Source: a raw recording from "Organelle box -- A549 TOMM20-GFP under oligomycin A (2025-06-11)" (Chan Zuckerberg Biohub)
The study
Live, uninfected A549 human lung adenocarcinoma cells, endogenously GFP-tagged at TOMM20 (mitochondrial outer membrane), are given oligomycin A (0.5 or 5 µM), which blocks mitochondrial ATP synthase, or DMSO vehicle, 3 h or 21 h before the first frame. Imaging is 3D on an Andor Dragonfly spinning-disk confocal; each condition has one well of nine fields.

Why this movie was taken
It is one field of well 05, oligomycin A 0.5 µM, from a collection comparing dose and exposure time with vehicle; it was not chosen for what it shows. Top left: TOMM20-GFP. Top right: brightfield, one plane. Bottom left: nuclear stain (DAPI channel). Bottom right: merge, GFP green, nuclei magenta. Only 3 frames, at 3, 4 and 5 h after treatment, so cells can move, divide or detach unseen between them, and there is no pre-treatment frame. 0.349 µm per pixel. GFP is a maximum projection that may not span the cells' whole depth. Fluorescence is reduced in size, with gamma 0.7 and fixed contrast; the brightest parts can saturate. Bleaching, drift and focus are uncorrected. Fields of one well may overlap and are not independent replicates.

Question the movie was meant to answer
Do the mitochondria, nuclei or cell shape change between 3 and 5 h after 0.5 µM oligomycin A, and if so how?

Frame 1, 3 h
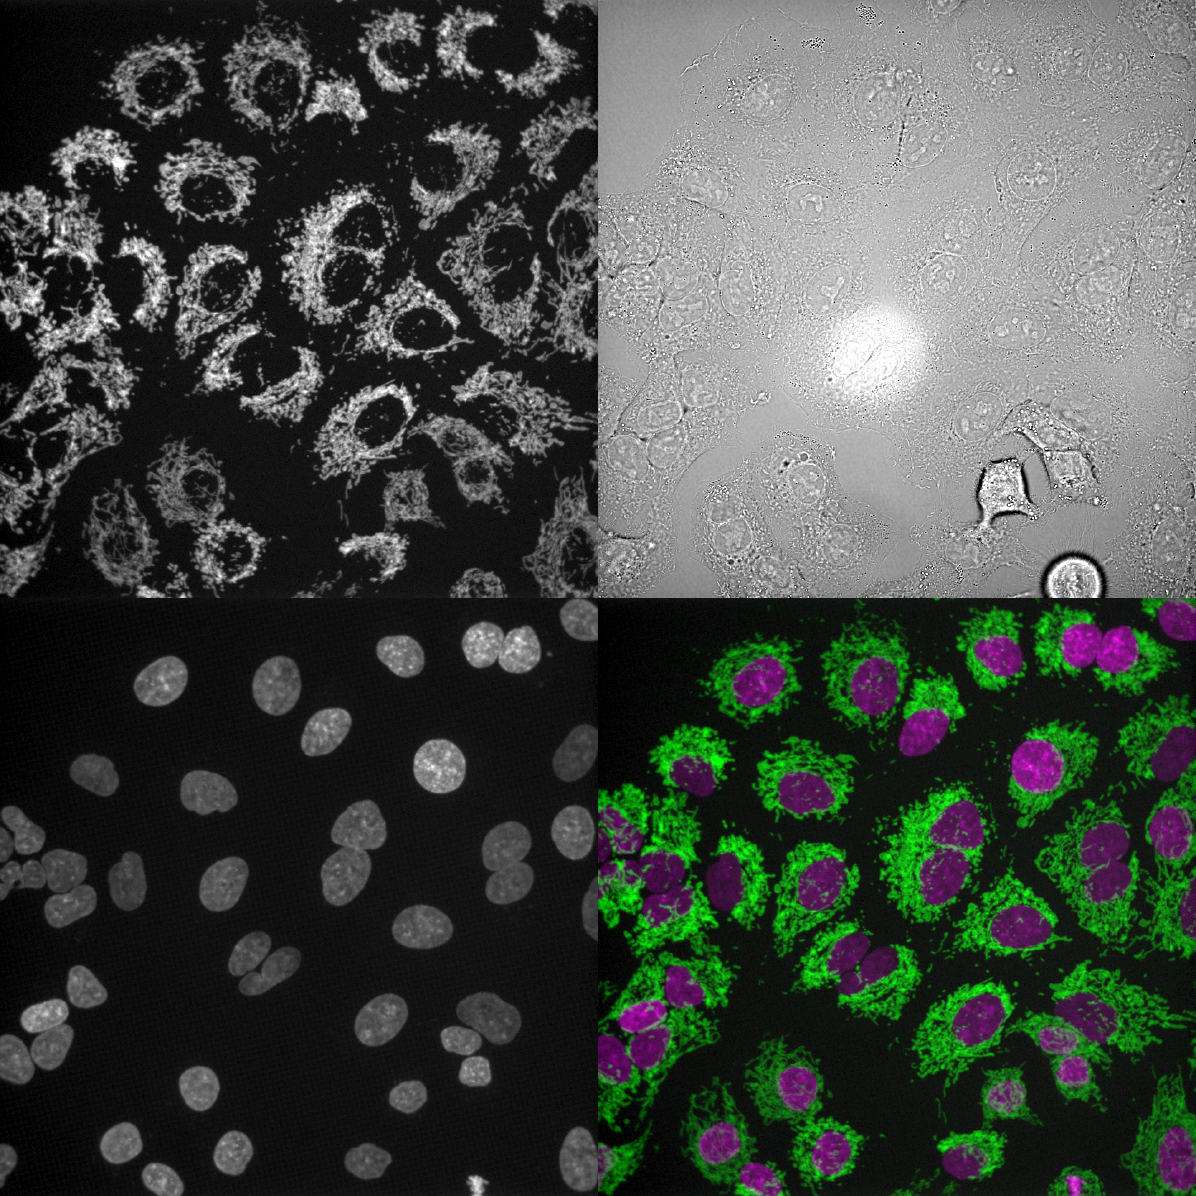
These are A549 lung adenocarcinoma cells, whose mitochondria normally form a network that is constantly reshaped by fission, fusion and transport along microtubules. TOMM20, an import receptor in the outer membrane, outlines that network but does not report ATP or membrane potential. Oligomycin A blocks proton flow through ATP synthase, so respiration slows and membrane potential tends to rise. In other cells this can promote fission or cleavage of the fusion protein OPA1, while glycolysis can sustain ATP, as it probably does in these tumour cells.

After 3 h of drug, most cells remain spread, with smooth oval nuclei and visible nucleoli, so there is no widespread death. Their mitochondria crowd around the nucleus, often as a crescent on one side, and many are short rods and granules, with isolated pieces toward the periphery. Other cells, notably near the lower left and right edges, keep longer, thinner tubules, so the population is mixed. Without a vehicle or earlier frame, this cannot be attributed to oligomycin.

Several nuclei are paired or lobed, and a few compact, refractile cells have small nuclei, perhaps stressed or recently divided. One rounded cell at the bottom edge holds condensed, ragged chromatin, probably in mitosis, though early death is possible.

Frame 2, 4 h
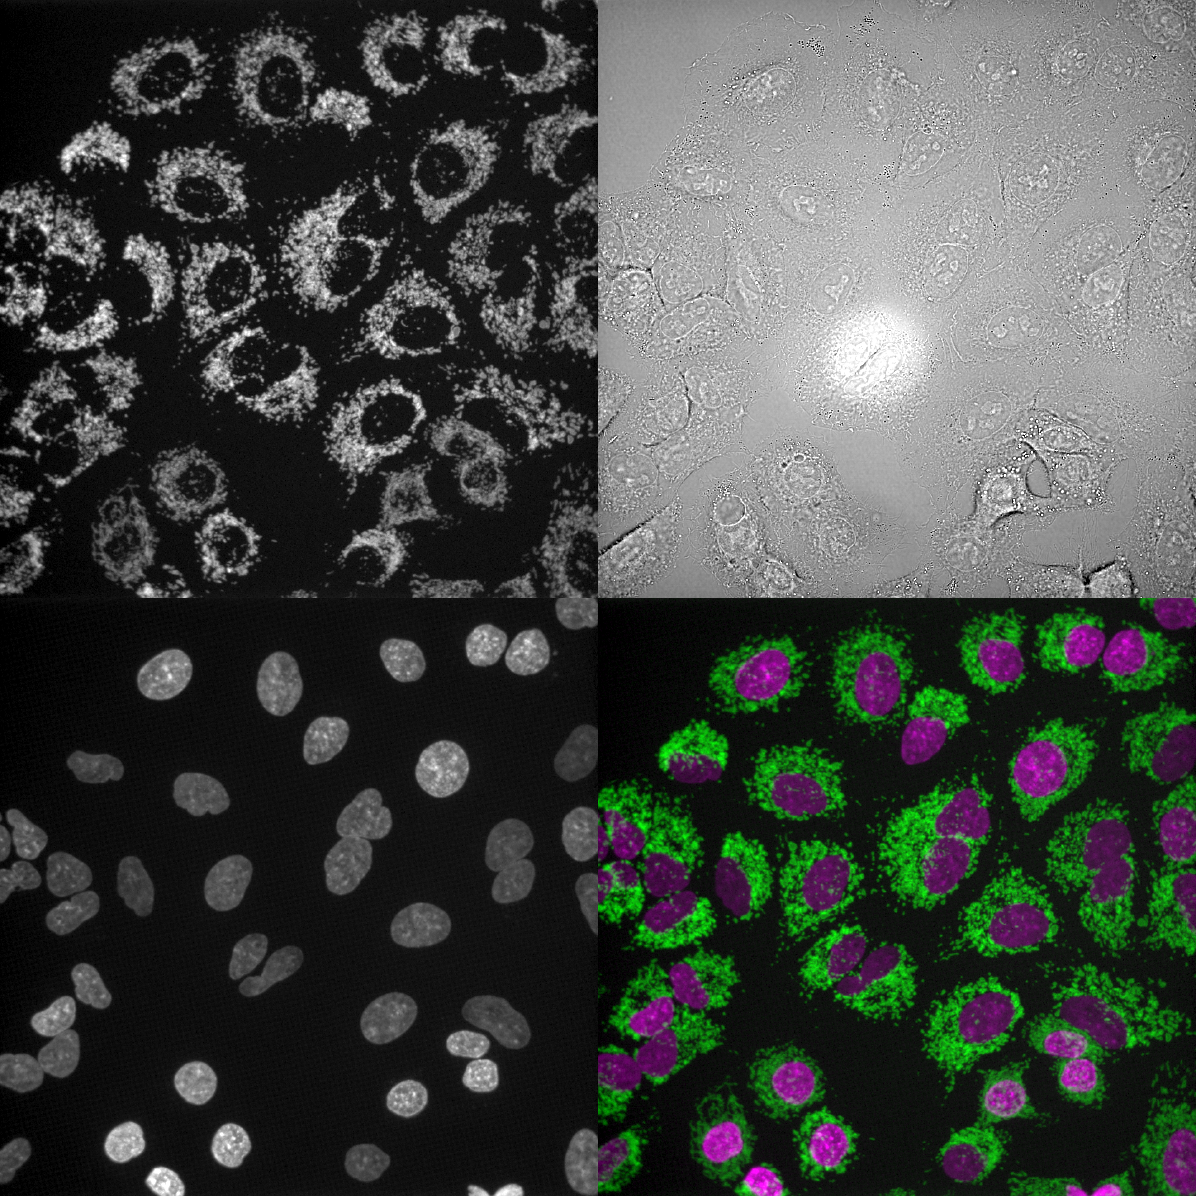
The mitochondrial network breaks up in most cells during this hour. Tubules and rods outlined by TOMM20 at 3 h are now mostly short granules, including in cells near the right edge that had long threads; a dim cell at lower left keeps some filaments. Fission, probably by DRP1, now seems to outpace fusion, perhaps because OPA1 is being cleaved; in HepG2 cells oligomycin removes its long, fusion-competent form within 2 h (PMC10247858). The fragments still lie on average about 4 µm from the nuclear edge, so the network is cut in place rather than collapsing inward, and defocus does not account for it. A vehicle field also loses long threads over its matching hour but keeps more rods and meshwork. Oligomycin therefore probably contributes, perhaps together with light stress from the first imaging.

The nuclei stay whole, but not all are unchanged. In at least six cells, in the lower-left group and the compact cluster at lower right, the nuclear stain rises about 1.5- to 2-fold while most outlines do not shrink. These nuclei are probably taking up or keeping more dye rather than compacting their chromatin; some vehicle nuclei brighten too, so the drug is not required.

A compact, refractile cell has flattened. Where the rounded cell lay, two spread cells now sit side by side with adjacent bright nuclei, supporting mitosis over death, though the division itself was unseen.

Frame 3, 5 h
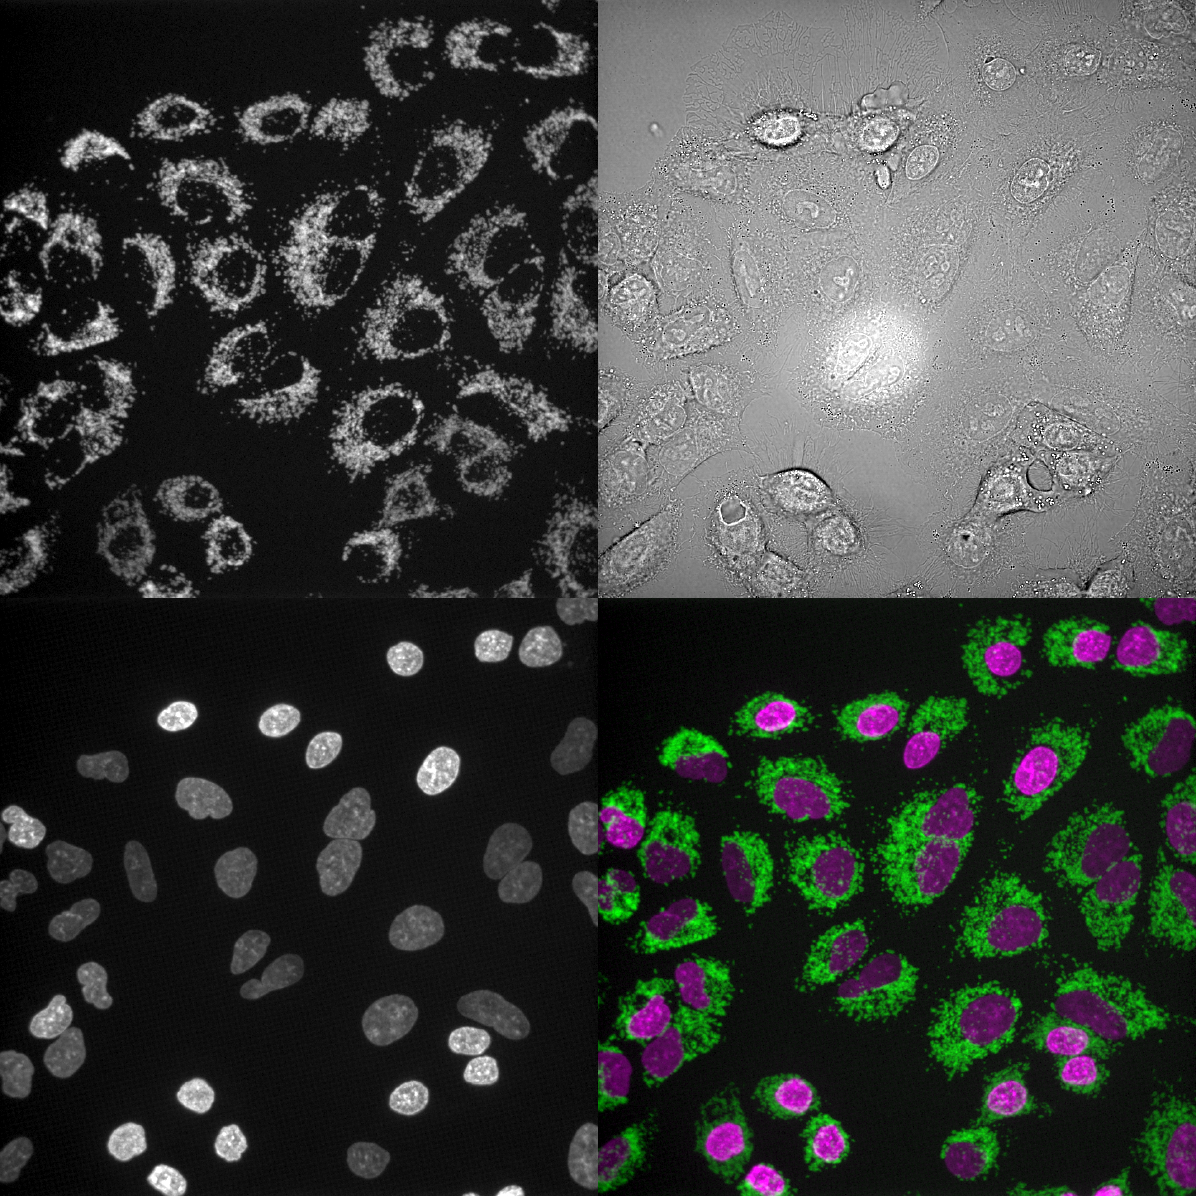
A subset of cells now pulls in its edges, while most neighbours stay spread. Two cells bordering the empty area at the upper left have drawn toward the cell group, leaving fine retraction fibres across the ground they covered; rounded blebs sit beside one. Two adjoining cells at lower left have contracted similarly. Their fragmented mitochondria pack into tight perinuclear rings, carried in with the shrinking cytoplasm. The two upper-left nuclei shrink to about half their outline and brighten two- to threefold, so their total stain changes little, as expected if they round up or compact. The lower-left nuclei were already bright at 4 h and now lose about a third of their outline. A few nuclei in still-attached cells along the top and at upper right also shrink and brighten.

Actomyosin tension probably exceeds weakened adhesion. Oligomycin and falling ATP are not needed to explain this: in one vehicle field a larger share of cells rounds up over the same hour, with small bright nuclei, so light, stain or culture stress is at least as likely. The nuclei remain whole, so death is not established; ordinary retraction or premitotic rounding is possible. Elsewhere mitochondria remain granular, with no clear regrowth of tubules or consistent further fragmentation. The cells' tolerance of the treatment now holds only for the majority.

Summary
A549 mitochondria balance fusion against fission while microtubules position them around the nucleus. Oligomycin A blocks ATP synthase, so these cells probably rely more on glycolysis. TOMM20 reports mitochondrial shape, not ATP or membrane potential.

At 3 h, the cells held a mixture of perinuclear rods, granules and longer tubules. By 4 h, most had lost long tubules and carried short granules, although one dim lower-left cell kept some filaments. Fission had probably outpaced fusion. Most cells stayed spread with intact nuclei, but at least six nuclei took on about 1.5 to 2 times more stain, mostly without shrinking. Two cells lay where a rounded cell with condensed chromatin had been, suggesting completed mitosis.

By 5 h, mitochondria remained granular without obvious recovery. A subset of cells contracted: two at the upper-left margin left retraction fibres, and two lower-left cells also drew in. Their nuclei became smaller in outline, and their mitochondria packed into tight rings. Most neighbours stayed spread, so fragmentation came before contraction but did not force it within this hour.

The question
Yes, all three change, but the movie answers the question only partly. Mitochondria change most widely, from mixed tubules and rods at 3 h to granules at 4 h, and stay granular at 5 h. Cell shape changes in a minority, mainly between 4 and 5 h. About a third of the nuclei brighten by at least half between 3 and 5 h, and most of those also shrink in outline; the rest change little.

Comparison fields separate these changes. Contraction and nuclear brightening also occur in vehicle, and were more widespread in the 3 h vehicle field than here, so they cannot be credited to oligomycin; light, stain or culture stress is likely. Loss of mitochondrial threads is a better candidate for a drug effect. It appeared over the first imaging interval in this field, in a second field of the same well and in a field already 21 h in the same dose, while two vehicle fields changed less. Because the 21 h cells still had tubules when imaging began, the drug may sensitise mitochondria to light rather than fragment them alone. This remains tentative: the difference from the 3 h vehicle field is small, and there is one well per condition and few fields. Three hourly frames cannot give rates or prove death.

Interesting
1. Neighbouring cells at the upper-left margin contract in the same interval. They could share weak adhesion or pull on each other through junctions. The contraction is clear; the coordination is uncertain. Frequent imaging with myosin and paxillin markers, with and without a ROCK inhibitor and at lower light dose, would test this, alongside a caspase reporter.

2. Nuclei brighten in two ways. In lower-left and lower-right cells the stain about doubles, mostly by 4 h and before any marked shrinkage, which compaction alone does not explain; more dye uptake or weaker ATP-driven efflux could, if the dye is a pump substrate. A549 side-population cells express the pump ABCG2 (PMC6000669). In the contracting upper-left cells the outline halves while total stain changes little, which fits rounding or compaction. The difference is clear, its causes unknown. A histone-fluorophore line and an ABCG2 inhibitor would separate these explanations.

3. A lower-left cell holds a large, clear, rounded compartment, roughly 8 to 10 µm across, beside its nucleus. It is already faintly visible at 3 h and gains a sharp border by 4 and 5 h. It may be a swollen endosome or macropinosome, or an engulfed space between cells. I am moderately sure of the structure, not its identity. LAMP1, fluorescent dextran and membrane labels in 3D would distinguish them.

